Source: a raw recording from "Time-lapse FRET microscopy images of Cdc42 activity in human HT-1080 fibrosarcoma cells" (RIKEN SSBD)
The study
Human HT-1080 fibrosarcoma cells transfected with a FRET biosensor for Cdc42 (11 recordings) or Rac1 (8 recordings) were replated on collagen-coated glass for about 1 hour and filmed during spontaneous random migration, to relate local GTPase activity to edge protrusion and retraction.

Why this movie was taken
It is one of the Rac1 recordings and was not chosen for what it shows. The cell expresses membrane-targeted Raichu-Rac1, in 10% serum, with no stimulus or drug recorded. Widefield, 60x oil. Left, grey: CFP + FRET emission, the amount of sensor, not activity. Right: FRET/CFP ratio, reporting Rac1 activity, blue (1.78) through green and yellow to red (2.18); brightness follows sensor intensity and very dim areas are black. Each panel is 123 µm wide (0.329 µm per pixel). There are 121 consecutive frames; the interval is uncertain (10 min in the archive, about 1 min more likely), so rely on frame numbers. Channels were background-subtracted and smoothed, without bleaching correction: slow whole-cell colour drift may be technical, fine speckle is noise, and ratios at dim edges or on debris are unreliable.

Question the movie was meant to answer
How does local Rac1 activity relate, in place and time, to protrusion and retraction of the cell edge?

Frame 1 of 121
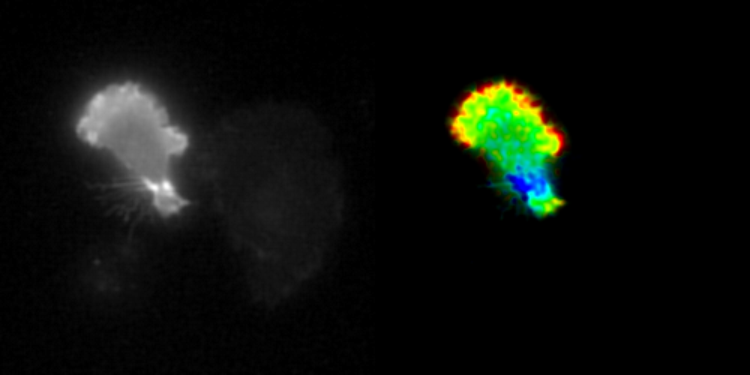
This HT-1080 fibrosarcoma cell crawls on collagen by coupling protrusion at one end to retraction at the other. From other work, GTP-bound Rac1 activates the WAVE complex, and Arp2/3 then builds the branched actin that pushes a lamellipodium outward, while RhoA-driven myosin contraction and adhesion release draw in the rear. The membrane-targeted Raichu sensor reports the local balance between GEFs that load Rac1 with GTP and GAPs that switch it off. With serum present and no added stimulus, the movie asks whether that balance rises and falls with the cell's own edge movements.

The cell is already polarised. Its broad, scalloped front carries the highest Rac1 activity in a band along the margin, including a lobe on one flank, and activity falls through the body to a minimum in the narrow rear neck. The very outermost rim is too dim to trust, but the wider gradient is clear. Thin fibres beside the neck look like retraction fibres, suggesting membrane recently withdrew there; the bright sensor signal at the neck is probably folded or crowded membrane, not activity. The tail tip has intermediate to high Rac1 activity, so it may hold a small competing protrusion. A large, barely expressing neighbour lies alongside. One frame cannot show which edges are moving.

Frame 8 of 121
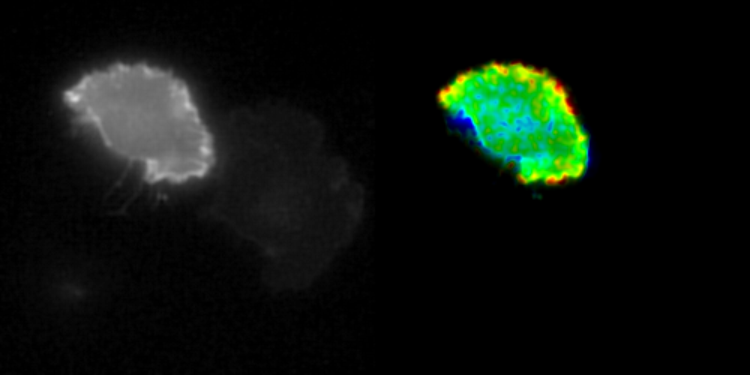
The cell has released its tail and reorganised its polarity, and low Rac1 activity marks each place that withdraws. The tail tip lost its raised activity by frame 2, while still extended, and by frame 3 the tail had been drawn into the body, leaving retraction fibres. Any competing protrusion there was therefore short-lived. Actomyosin contraction and adhesion release probably drove this recoil.

Freed from its rear anchor, the cell spreads into a broad oval. The front keeps its Rac1-rich margin, and from frame 5 the former rear corner beside the neighbour gains activity as it pushes out a new lamella. Rac1 GEFs have probably been engaged at new adhesions there.

The opposite flank switches the other way: its Rac1 activity is high through frame 6, weaker in frame 7, and at a minimum in frame 8 as the edge pulls in. The fall seems to begin before withdrawal, though the dim collapsing margin makes its lowest ratio uncertain. The mild decline in the interior may be technical.

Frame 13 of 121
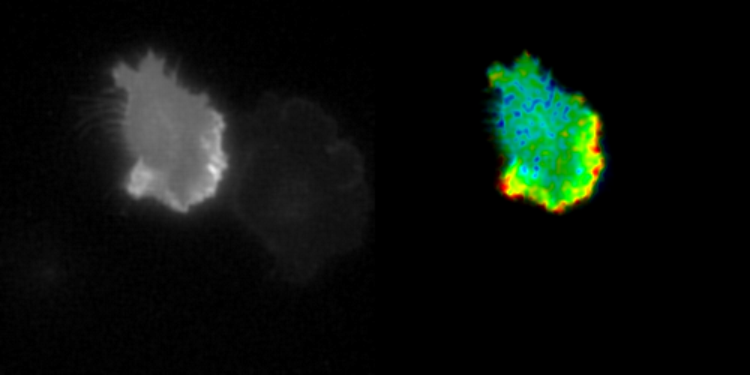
The cell is turning its polarity around: the former rear becomes the front as the original front loses Rac1 activity. The lamella at the old rear keeps its high activity and enlarges, advancing roughly 9 µm and, from frame 11, pushing a lobe sideways. With the margin facing the neighbour, it forms one continuous Rac1-rich front by frame 13.

The original front fades mainly from frame 11 onward, becoming spiky and low in activity while its tip stays extended. Its side toward the neighbour draws inward in frames 12–13 as activity there falls. Loss of Rac1 therefore precedes any withdrawal of the tip, probably because Arp2/3-driven lamellipodial growth stops while adhesions still hold. The opposite flank retracts fastest over frames 8–10, leaving retraction fibres.

Because the new front stays high, bleaching alone cannot explain this redistribution. Competition for limited Rac1 activators or membrane tension could link the two ends, but neither is measured.

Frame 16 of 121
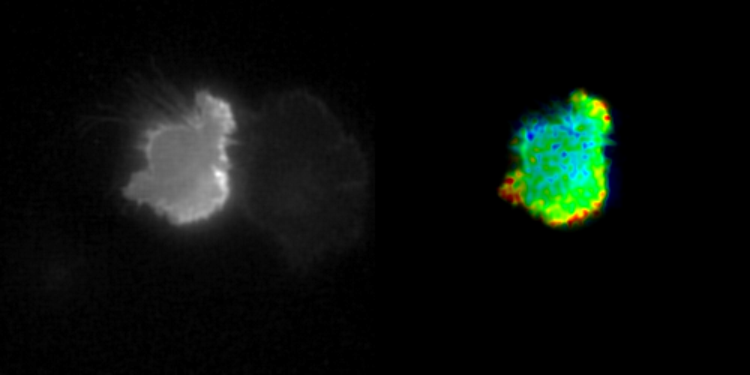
The cell completes its polarity reversal by letting go of its former front. In frame 14 that end is still extended but concave and low in Rac1 activity. By frame 15 it has withdrawn roughly 15 µm into a rounded edge, leaving a fan of retraction fibres. Loss of Rac1 therefore precedes collapse by several frames. The long hold and sudden recoil suggest that adhesions resisted contraction, then released together, though neither is imaged.

The thin high-ratio rim on the collapsing edge in frame 15 is probably a motion artefact: it abuts an equally sharp low band and is gone by frame 16.

The new front keeps its Rac1-rich margin and advances about 5 µm. At the old front's base, the shoulder beside the neighbour also stays active. It resists the collapse and stands out as a lobe, widening slightly toward the neighbour. By frame 16 activity has dipped between this lobe and the main front, so the cell may now hold competing protrusions. The opposite corner also persists, but its patchy ratio is less certain where it is dim.

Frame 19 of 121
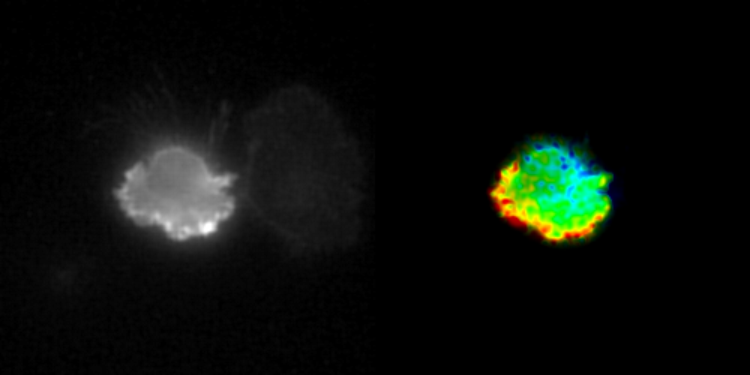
The cell resolves the competition between its protrusions: the lobe beside the neighbour loses, and one broad front remains. The lobe's connection to the main front weakens first. By frame 17 the margin between them has bowed inward and Rac1 activity there is low. Within the lobe, high activity shrinks to part of its outer rim by frame 18, while the lobe stays extended. It then recoils about 20 µm by frame 19, leaving retraction fibres, again fitting abrupt adhesion failure under contraction. Because some activity persisted just before recoil, complete Rac1 shutdown was not required; pulling from the body may have overcome a weakening attachment.

The opposite corner, uncertain at frame 16, now proves to be a real Rac1-rich protrusion. It broadens and joins the main front in a continuous active crescent by frames 18–19, while the front advances about 5 µm. Uneven sensor brightness there probably marks ruffled membrane. The crescent now faces a low-Rac1, rounded rear.

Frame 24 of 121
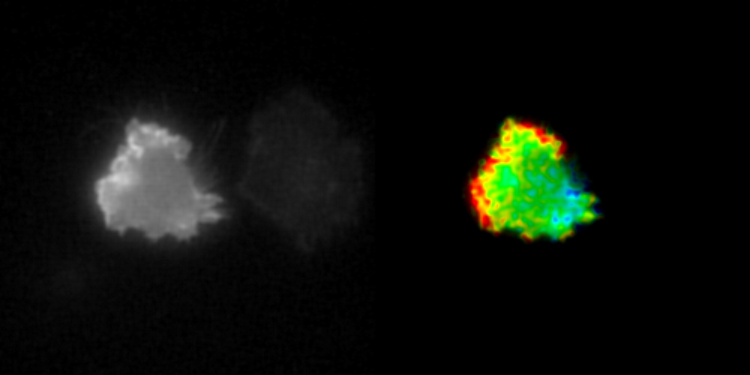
The cell turns its front again, away from the neighbour, and reactivates part of the rear that had just collapsed. The low-Rac1 zone there shrinks by frame 20 as the margin becomes ragged. A small lobe emerges in frame 21 with intermediate activity, extends roughly 10 µm and carries a strongly active rim by frame 24. Rac1 peaks after outgrowth begins, so it may reinforce a protrusion already under way; one-frame sampling leaves the trigger unresolved. The lobe regrows over the fan of retraction fibres, where remaining adhesions could favour re-spreading.

The flank far from the neighbour keeps its Rac1-rich margin and advances about 6 µm, merging with this lobe. The part of the crescent nearer the neighbour loses activity over frames 21–23 yet mostly stalls rather than withdraws, so Rac1 loss need not mean immediate retraction. Beside the neighbour, the low-Rac1 margin flattens inward, leaving fibres and a pointed corner, probably the new tail. Contact repulsion is possible but untested.

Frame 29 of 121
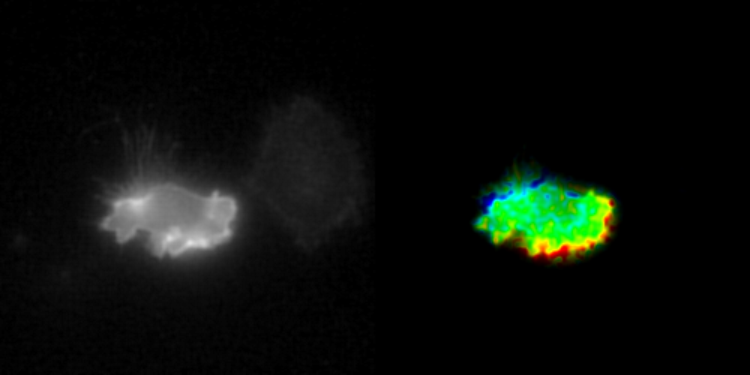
The cell turns its front back toward the neighbour's side and discards its other protrusions. The pointed, low-Rac1 corner I called the probable new tail instead becomes the winning front, which also weakens the contact-repulsion idea. It fills out with patchy activity in frame 25, then gains a Rac1-rich rim by frame 28 and advances about 5 µm, so Rac1 rises with outgrowth rather than clearly before it.

Meanwhile the crescent splits into competing lobes by frame 26. The regrown lobe loses rim activity over frames 27–28 while still extended, then recoils roughly 20 µm by frame 29, leaving a fan of retraction fibres: the same Rac1 loss, hold and release as before, probably driven by contraction. The far-flank lobe loses activity piecemeal; one part stays high until frame 28, and the lobe withdraws only partly.

Frame 29's very low collapsing margin may be exaggerated by fast motion, but the opposite front was already active in frame 28.

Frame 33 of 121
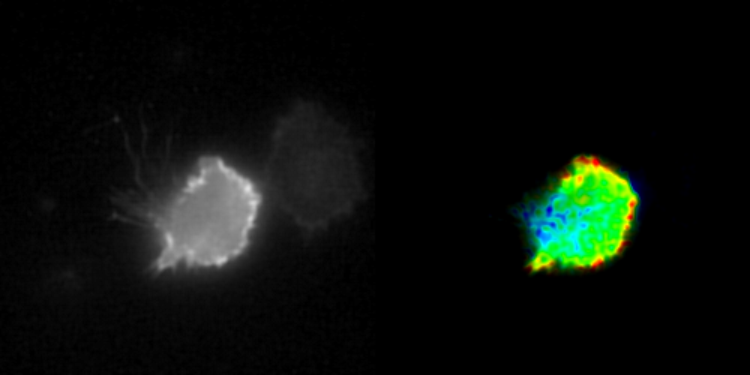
The cell consolidates into a single front moving toward the neighbour. The far-flank lobe, only partly withdrawn at frame 29, recoils about 14 µm by frame 30, although parts of it still carried intermediate Rac1 activity. As with the earlier lobe beside the neighbour, complete Rac1 shutdown was not needed. Bright sensor at the new rear is probably membrane crumpled by the collapse; it largely disperses by frame 33, while Rac1 there stays low.

With its rear released, the cell advances its Rac1-rich margin steadily, about 8 µm toward the neighbour. A lobe at that margin's leading corner extends about 11 µm, partly over previously abandoned substrate, and its tip activity strengthens in frames 32–33, again after outgrowth begins.

The neighbour is changing too: its spread area has fallen by roughly a third since frame 28. Close approach has not stopped the front, which further weakens the idea that contact repels this cell, but the neighbour may itself be yielding; whether contact makes it do so is unknown.

The opposite side stalls after frame 31 as its Rac1 band breaks up. Its rear corner stays active yet narrows into a spike while the adjoining margin withdraws, so persistent adhesion probably holds it, rather than protrusion.

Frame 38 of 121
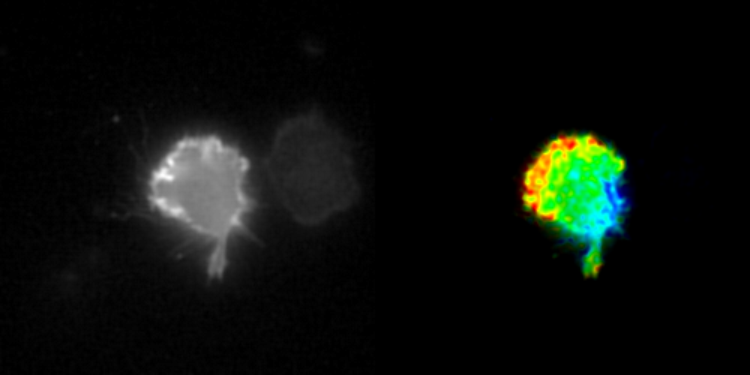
The cell reverses polarity again, turning its front away from the neighbour, so the single front I described at frame 33 was short-lived. Its active rear spike recoils roughly 12 µm by frame 34 despite having carried high Rac1 activity, which fits adhesion rather than protrusion having held it. The cell briefly rounds up, then a Rac1-rich patch beside the collapsed rear broadens from frame 35 as the margin advances about 9 µm by frame 38. Rac1 rises together with this outgrowth, and bright folds there probably mark ruffling.

The margin facing the neighbour loses activity piecemeal over frames 35–37 while holding its position, and withdraws about 5 µm only in frame 38: loss, hold and release once more. Contact repulsion becomes plausible again, though contact is not resolved and the neighbour is still contracting, with about half the spread area it had at frame 8.

The body moves away from an almost stationary attachment, drawing it into a narrow tail. The tail tip keeps intermediate to high Rac1 activity, as in frame 1, so local activity alone does not make a winning front.

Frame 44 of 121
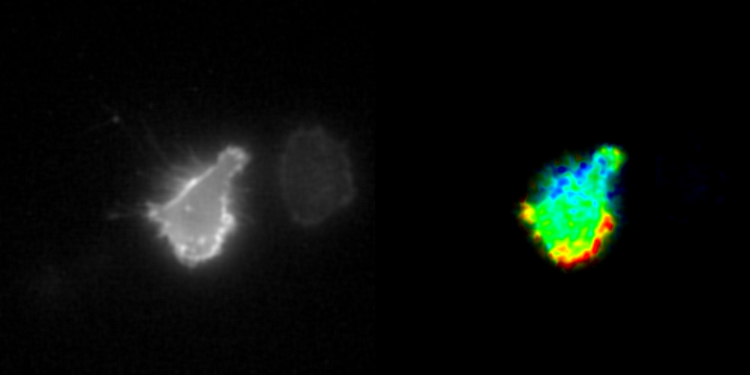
The cell swings its front through well over a quarter turn, to the side where its tail had been anchored, so the front I described at frame 38 was also short-lived. The old tail thins, its tip loses most of its Rac1 activity in frame 40, and it recoils by frame 41. Meanwhile the active band slides progressively along the margin toward the tail base, about 135° in all, rather than switching off and reappearing elsewhere. That edge advances as Rac1 rises, by another 9 µm or so over frames 41–44, so activity again accompanies outgrowth.

The opposite margin becomes spiky in frame 39 while parts remain active, loses activity in frame 40, then collapses into a taut, low-Rac1 edge with retraction fibres. Its sensor signal is bright, probably from crumpled membrane, so sensor abundance does not explain its low ratio.

The corner nearest the neighbour briefly protrudes, then stays nearly fixed as the body leaves, becoming the new tail. Its tip keeps intermediate activity, suggesting a tail can be a stranded former protrusion. By frame 44 an active corner persists on the far flank, perhaps also held by adhesion.

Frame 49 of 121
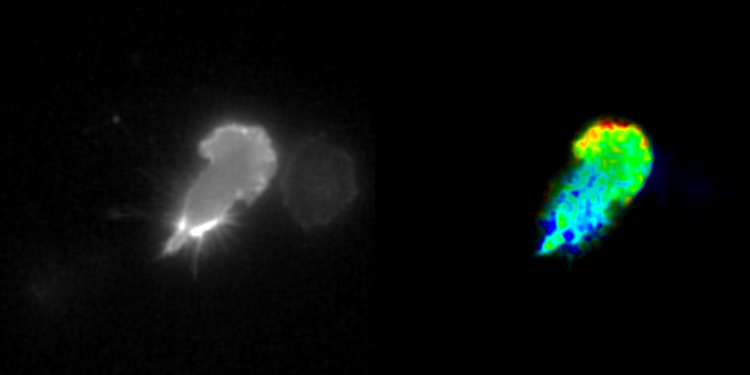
The cell reverses polarity once more, turning the tail near the neighbour back into its front. This shows that a stranded protrusion can be rekindled, although earlier tail tips with similar activity simply recoiled. The tail tip broadens in frame 45 while its Rac1 is still mostly intermediate. A stronger active rim appears in frames 46–47, and by frame 49 the lobe has advanced about 8 µm and more than doubled in width. Rac1 again appears to reinforce outgrowth already under way.

The old front remains highly active in frame 45, so its shutdown did not trigger this regrowth. Its rim then breaks up piecemeal, leaving one active corner until frame 48. The adjoining margin collapses by frame 49, with retraction fibres and bright, probably crumpled membrane. The corner loses activity but stays anchored as a thin new tail. Opposite changes at the two ends fit competition, perhaps through membrane tension or shared activators.

The new front expands right beside the neighbour, weakening contact repulsion again; its strongest activity lies away from that interface.

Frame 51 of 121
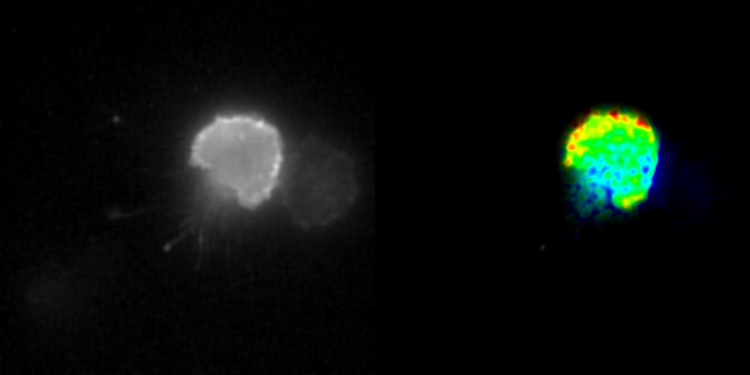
The cell completes its latest reversal by releasing the anchored tail, leaving the regrown lobe as its front. The tail was already low to intermediate in Rac1 at frame 49. By frame 50 it has snapped about 20–25 µm into the body, leaving retraction fibres and a small sensor-bearing remnant where its tip was attached. This is again loss, hold and release; probably contraction pulled the membrane away faster than the last adhesion could detach.

The Rac1-rich front survives the recoil, rounding out and advancing by only about 3 µm. Its active band spreads along the flank away from the neighbour, while the body behind stays low.

At the rear corner beside the neighbour, the cell starts another protrusion. A small tag with intermediate activity at frame 50 becomes a broader lobe with higher activity at frame 51, so Rac1 again rises with outgrowth. The margin between this lobe and the front loses activity without obvious withdrawal, so the cell may be entering another competition between protrusions.

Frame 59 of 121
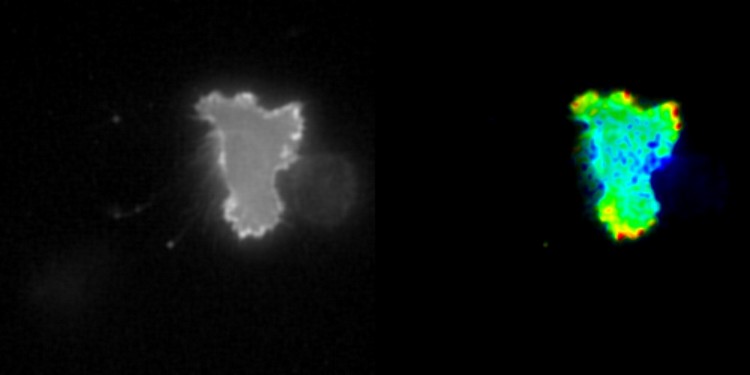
The cell turns its expected competition into a tug-of-war between two opposite Rac1-rich ends, stretching the body into a waisted column. The lobe beside the neighbour fills out by frame 54, with a strong rim, and advances about 10 µm overall. The original front gains about 7 µm, and up to 11 µm at its corner nearest the neighbour, so the lobe's growth did not require shutting down the front.

A third contender, on the flank away from the neighbour, separates from the front by frame 54. It becomes spiky and narrows over frames 55–56, yet a Rac1 hotspot persists at its tip before it withdraws about 8 µm by frame 58 and about 10 µm by frame 59. Local activity again could not save a weakening protrusion, probably because tension from the diverging ends pulled its adhesions free.

The neighbour-facing margin, losing activity at frame 51, still creeps outward to frame 53 and then draws in by only about 3 µm by frame 56. Its waist therefore forms mainly because the two ends push out past it, and signal from the adjoining neighbour makes its lowest ratio uncertain. By frames 58–59 the front itself divides into two active corners around a less active notch, and the opposite lobe's advance slows.

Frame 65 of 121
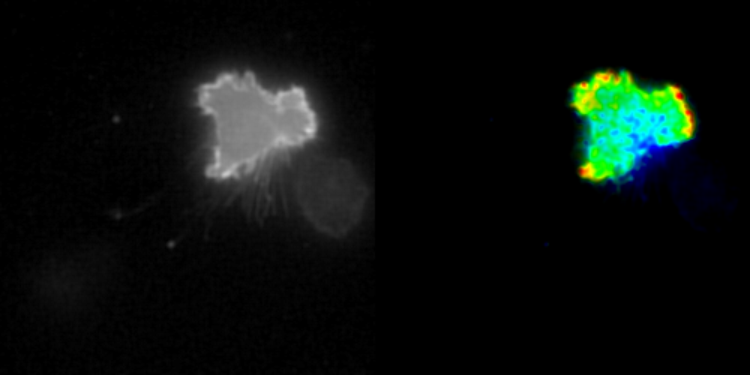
The cell ends the tug-of-war by giving up the lobe beside the neighbour. That lobe narrows and its Rac1 activity falls in frame 60, then most of its rim is low to intermediate by frame 61 while it remains almost fully extended. It then withdraws about 16 µm over frames 62–63, leaving a fan of retraction fibres: another loss, hold and release, probably powered by actomyosin contraction. The bright fold along the new rear in frame 63 is probably crumpled membrane and soon fades.

The opposite end barely moves before this release, but gains about 5 µm afterward, so the detached rear may have relieved tension on it. It does not become one front: the notch deepens in frame 62, separating two Rac1-rich lobes.

From frame 63, the rear corner away from the neighbour gains activity while pushing out about 3–4 µm. It is probably a new contender, although a residual adhesion could also help form the corner.

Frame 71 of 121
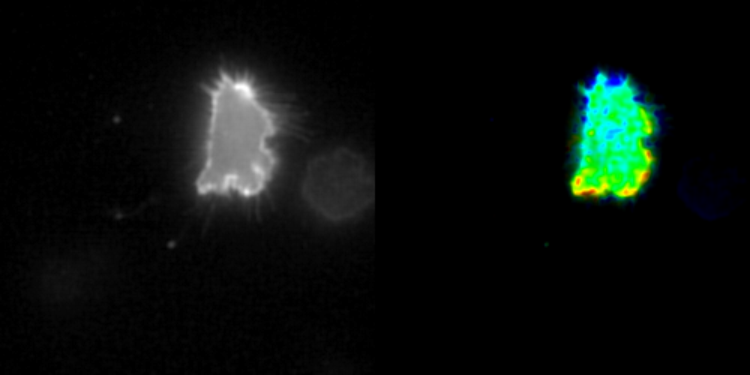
The cell reverses polarity again, and the rear corner I called a probable new contender at frame 65 becomes the main front. It broadens from frame 66, with patchy Rac1 activity, while both old-front lobes are still active. Shutdown of the old front was therefore not needed to start it.

The old lobes first merge, their notch filling with a nearly continuous active margin by frame 67. The lobe nearer the neighbour then loses rim activity over frames 67–69, sharpens to a point and recoils about 12 µm by frame 70, leaving retraction fibres: loss, hold and release once more. With the remaining old front also dimming, the cell is briefly almost unpolarised.

By frame 71 a Rac1-rich rim lines the new front, now about 5 µm advanced, and spreads up the neighbour-facing flank, which has begun to re-extend. Recoil may have freed membrane or Rac1 activators, but neither is measured. The opposite end is low in activity and spiky yet still extended, its bright membrane probably crumpling.

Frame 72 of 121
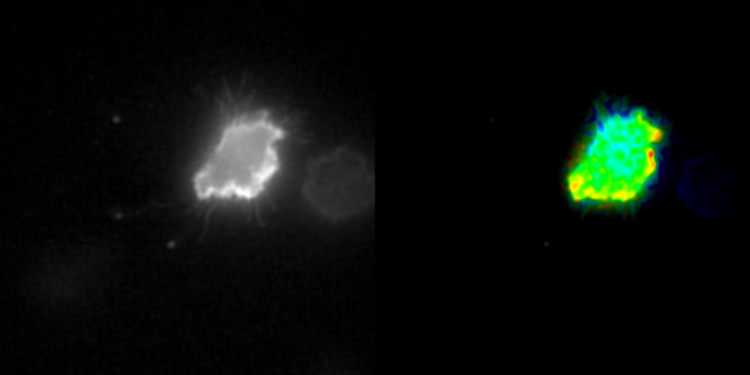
The cell completes the reversal by releasing its old front. That end was still extended at frame 71 with low Rac1 activity. It has now recoiled about 14 µm into a blunt, low-activity rear, leaving a fan of retraction fibres, and the adjoining flank away from the neighbour draws in with it. This is loss, hold and release again, with actomyosin contraction probably overcoming the last adhesions.

The new front holds its ground but gains only about 1 µm, so the release has not yet sped it up. Its Rac1 activity becomes more continuous as the small notch fills, although its strongest spots soften.

The neighbour-facing flank may now compete with it. The upper lobe there pushes out roughly 3 µm as its tip activity rises, and a strong patch persists just below, while the corner joining this flank to the front loses activity. Recoil could also have displaced or reshaped this lobe, so one frame does not prove independent protrusion.

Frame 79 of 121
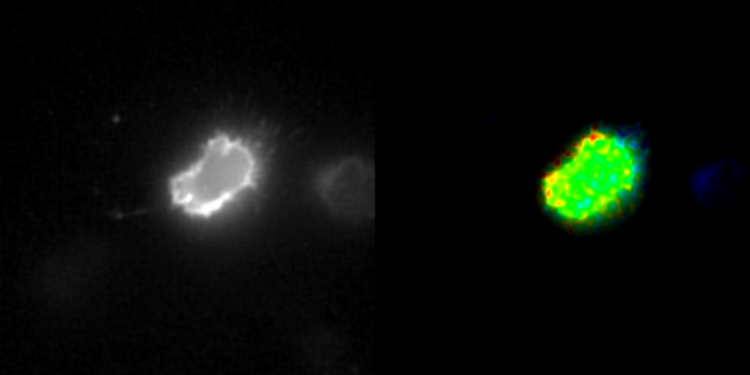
The cell replays its tug-of-war, and the lobe on the neighbour-facing flank loses. That lobe does prove to be an independent protrusion: over frames 73–75 it advances about 5 µm with a strongly active rim, while the front narrows to its far corner, where Rac1 activity also rises. The low-activity corner between them draws in, and the body stretches into a column.

By frame 77 the lobe has lost most of its rim activity while still extended. It becomes low and spiky as it starts withdrawing in frame 78, then is about 15 µm back by frame 79, leaving retraction fibres: loss, hold and release again, probably powered by contraction.

The surviving front has gained about 8 µm, its activity patchier after the recoil. A sensor-bearing remnant ahead of it moves toward the cell and disappears by frame 78, probably reeled in on a membrane tether. A hotspot at the far-flank rear corner in frame 79 could be a new contender, or a motion artefact. The ratio has also risen across the whole body since frame 71; that may be technical, so only differences within the cell can be read as local Rac1 control.

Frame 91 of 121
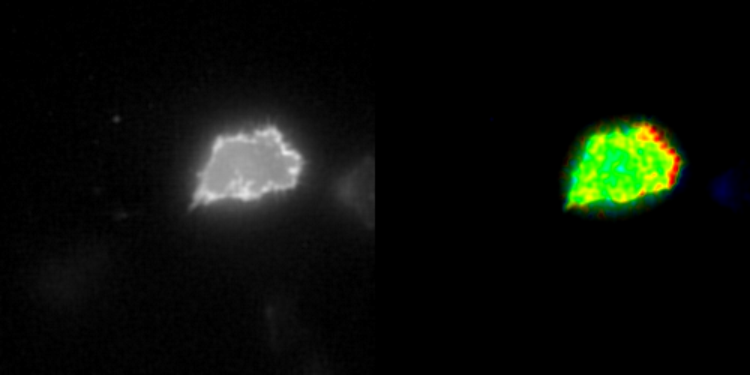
The cell turns its polarity around yet again, and the frame 79 hotspot proves to be a real contender rather than a motion artefact. It broadens into a lobe with a Rac1-rich rim and advances about 5 µm by frame 83. The old front dims by frame 81 while still extended, then partly withdraws, about 9 µm by frame 84, leaving an anchored corner: loss, hold and release again.

The new lobe does not keep the lead. From frame 83 the active zone shifts around the margin to a corner facing the neighbour. By frame 85 the lobe's tip has dimmed and stalled, and it then draws back about 5 µm by frame 91, gradually rather than in one recoil. The favoured side fills in as a continuous Rac1 band and advances about 12 µm over frames 83–91, re-covering about half of the ground the last lobe gave up, perhaps on residual adhesions.

The anchored corner regains activity over frames 85–89 while advancing only about 2 µm, then dims and narrows to a pointed tail by frame 91. Rac1 activity with so little protrusion there suggests that tension or adhesion also limits outgrowth.

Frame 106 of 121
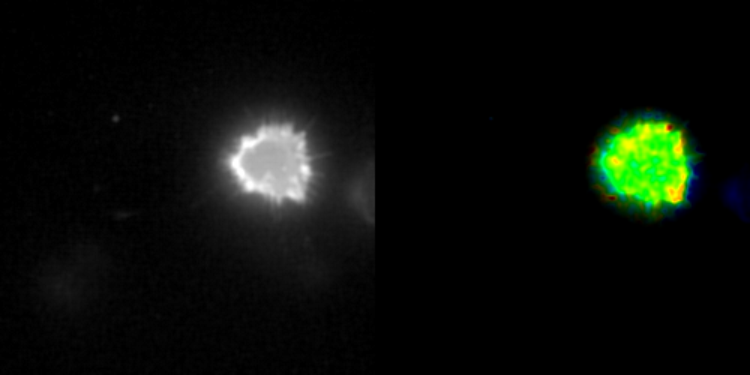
The cell shifts from travelling to contracting, losing its polarity as no protrusion holds. The pointed tail releases in frame 92, withdrawing about 10 µm and leaving a fibre. The cell then rounds out, and the flank between old tail and front gains a Rac1-rich rim and advances about 5 µm by frame 98. That rim fades by frame 99 while still extended, and the flank draws in from frame 100 by about 5 µm: loss, a short hold, then withdrawal slower than the earlier recoils.

The neighbour-facing front gains only about 3 µm, then stalls although its rim stays active through frame 99. Its band fragments into hotspots, leaving one clear active corner at frame 106.

From frame 96 to 106 the spread area shrinks by roughly a quarter, with fibres radiating nearly all round. Actomyosin contraction is probably outpacing Rac1-driven spreading. The brighter sensor probably reflects a thicker cell, which may itself blur ratio differences, and the high ratio throughout the body continues an earlier whole-cell rise that may be technical. Entry into mitosis or light damage could also cause rounding, but neither is shown.

